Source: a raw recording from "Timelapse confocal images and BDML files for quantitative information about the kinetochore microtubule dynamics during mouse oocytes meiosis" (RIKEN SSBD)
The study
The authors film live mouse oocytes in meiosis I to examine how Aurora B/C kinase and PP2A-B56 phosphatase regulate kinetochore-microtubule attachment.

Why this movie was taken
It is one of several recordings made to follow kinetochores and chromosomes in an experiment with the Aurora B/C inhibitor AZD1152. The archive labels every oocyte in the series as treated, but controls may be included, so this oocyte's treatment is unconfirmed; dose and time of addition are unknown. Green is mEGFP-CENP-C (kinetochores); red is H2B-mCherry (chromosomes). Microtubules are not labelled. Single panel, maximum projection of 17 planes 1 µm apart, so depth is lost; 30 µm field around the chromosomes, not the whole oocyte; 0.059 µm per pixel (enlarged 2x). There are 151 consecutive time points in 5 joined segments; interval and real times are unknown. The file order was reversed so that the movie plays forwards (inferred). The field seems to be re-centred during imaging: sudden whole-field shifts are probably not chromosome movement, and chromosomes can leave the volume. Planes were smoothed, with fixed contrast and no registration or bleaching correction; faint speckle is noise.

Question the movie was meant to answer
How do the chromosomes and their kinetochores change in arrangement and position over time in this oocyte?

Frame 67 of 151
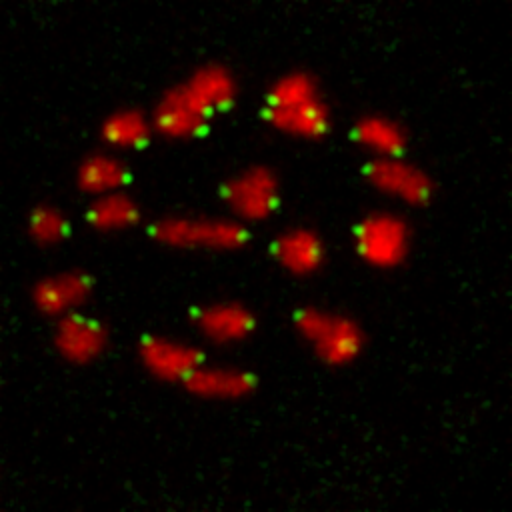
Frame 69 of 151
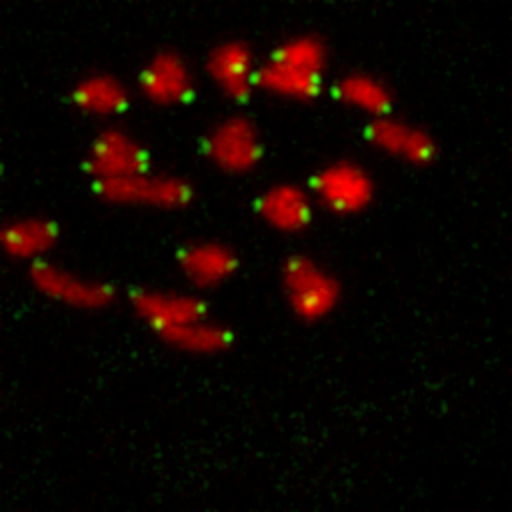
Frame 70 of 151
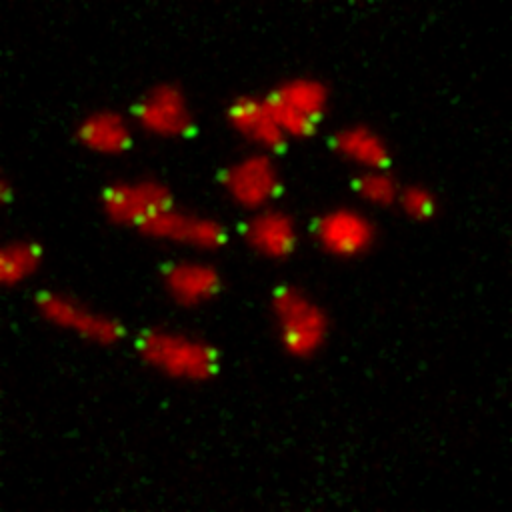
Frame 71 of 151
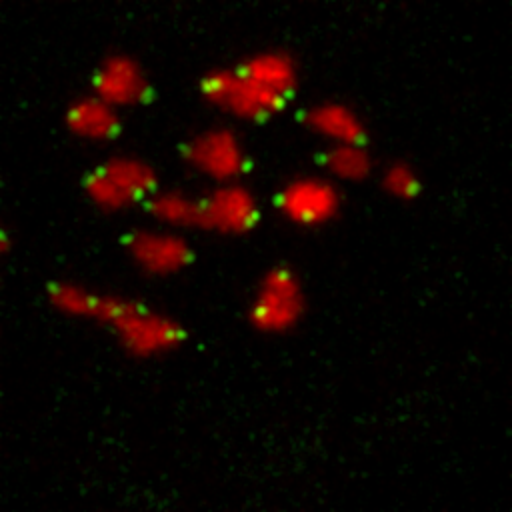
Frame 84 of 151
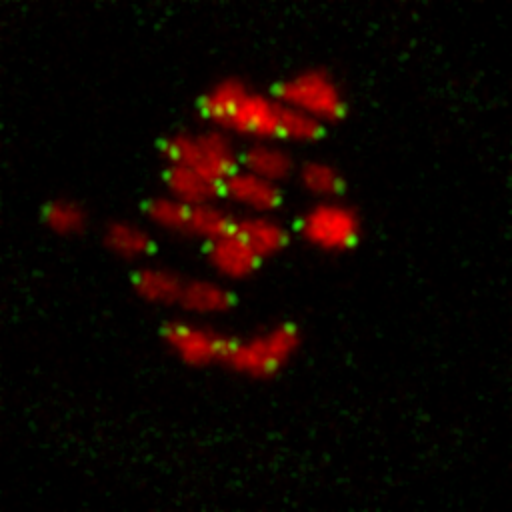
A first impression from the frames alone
Several bivalents, not one, show H2B split into two bodies while the homologs stay paired. Seen: the split noted at one end of the array at frames 70-71 is not unique. A second bivalent at the opposite end shows two H2B bodies with one CENP-C focus at each outer tip at frames 78-91, spanning roughly 6.5 µm at frame 82. A lower rod also has a dark waist at frames 82-86. In each, the halves stay collinear and travel together, and no anaphase follows for dozens of frames. Established: crossovers plus arm cohesin should hold homologs together until separase acts. Inference: some bivalents may be held by a thin, extensible chromatin link too dim for H2B-mCherry, perhaps with a single terminal crossover, and can survive strong stretching. True separation with later chance alignment, or tilt in depth, is less economical but possible.

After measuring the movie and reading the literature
Paired chromosomes stretch, gap open, and close again
In this dividing mouse egg two chromosome pairs are pulled until their middle looks almost empty of chromatin while the halves still move together, and one of the two closes again into a solid rod several times, so at least that pair is probably still tied by a thin link, much as already described for overstretched pairs in mouse and human eggs.

The tests that would settle the mechanism could not be run: the data are maximum projections without cohesin, crossover or microtubule labels. What follows is what the pixels show.

Homolog pairs should be held by crossovers and arm cohesin until anaphase (established knowledge). The first reader saw pairs that look split while staying aligned. Two of three bivalents measured have a true gap; the third has only a waist.

The right-end bivalent (frames 64-80) keeps about 90% of its peak H2B at the waist when its kinetochores are 3.6 µm apart, 13% at 5.7 µm, 66% at 4.2 µm and 14% at 5.9 µm. It opens and closes repeatedly (rho -0.93, repeated frames of one object) with roughly constant H2B. The left-end bivalent is open through frames 77-91 (waist 6-31%), but its first splitting was off-field and its closure was not seen. The lower rod thins to 34-37%, and its waist does not follow distance significantly.

Projection cannot hollow out a tilted solid rod, but it does shorten lengths, so thresholds are uncertain. Axes are steady (SD 2.5-4.7°), and ends move together better within pairs than between two different bivalents (0.57-0.80 against 1.25-1.74 µm). A test for leftover chromatin in the gap was not significant. Anaphase comes at about frames 148-150.

One of three other oocytes repeats it clearly. In L5 a bivalent goes rod, waist, rod, gap over frames 60-66 (waist 0.90 to 0.12, rho -0.93, n=7). Its halves then appear to drift to 8.7 µm, identity uncertain, so it may have separated. L9, little stretched, has one faint case and one ambiguous. L1 is stretched yet gave no detections, so stretch alone is not sufficient. Drug state is unconfirmed everywhere, so nothing can be said about Aurora inhibition.

A persistent link is therefore well supported for the right pair, less so for the left. Its nature (thin chromatin, single crossover) is inference.

The phenomenon is known. Sakakibara et al. (PMC4507009) described hyperstretched mouse bivalents with no detectable H2B in the middle, stable axes and a possible remaining connection, in aged oocytes beyond 12 µm. Zielinska et al. (PMC4755749) found central gaps in 10% of human bivalents. What is left as new is repeated closure at much shorter projected lengths, in two tracked bivalents from two oocytes. I did not find that in the passages read. The study's own paper was not found.

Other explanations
Depth tilt of one continuous rod: about 3%. A tilted rod projects shorter, not hollow. Tilt does make the distances, and so any opening threshold, uncertain.
Already separated univalents that stay aligned: about 8% for R, about 20% for L. For: L stays open f77-91, and the L5 pair later comes apart. Against: R's repeated closure, steady axes, coordinated motion; published univalents oscillate independently over >10 µm.
Halves of different bivalents wrongly paired: about 3% for R (single rod before and between openings), somewhat higher for L (never seen as one rod with certainty).
Display, bleaching or noise: about 1%. Ratios are within-object and return to 0.9; background is about 2 grey levels.

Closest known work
Nearest: PMC4507009 (opened; Sakakibara 2015). Live mouse oocytes with 2mEGFP-CENP-C and H2B-mCherry. Hyperstretched bivalents have no detectable H2B-mCherry in the middle, keep a stable axis for up to 233 min and are said to be possibly still connected. Same: gap, alignment, inferred link. Differs: aged mice, KT distance >12 µm, separation into univalents before most segregation errors; here 4-7 µm projected, repeated closure, age unknown.
PMC4755749 (opened; Zielinska 2015): human oocytes, 10% of bivalents with central gaps up to 3.2 µm under tension, read as functional bivalents with weak arm cohesion; single-time-point scoring, no reversibility in the passages read.
PMC3816256 (opened): Sgol2/MCAK limit bivalent stretching in mouse oocytes; loss gives terminalised-looking chiasmata without cohesin loss on inter-chromatid axes.
PMC2615114 (opened): fly achiasmate homologs separate and rejoin, joined by heterochromatic threads; different organism and chromosome type.
Left as new: repeated opening and closing well below 12 µm, in 2 tracked bivalents from 2 oocytes. Not found in the passages read, but the papers were read around keywords, not in full.

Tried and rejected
A line-profile screen over all KT pairs gave thousands of false hits and was dropped. A strict one-KT-body detector found only the left pair and missed R and visible L5 splits; it was relaxed after seeing this, so its counts are descriptive. Two-sided tail comparison was contaminated by neighbours and not significant. Ranking R's H2B against other bivalents failed because R was never among the isolated components. In a check the 'L' values at f92 (0.77) and f95 (0.89) were discarded: the chosen spots lie on another rod, not on the left pair seen in a check, so they are not evidence of re-closure.

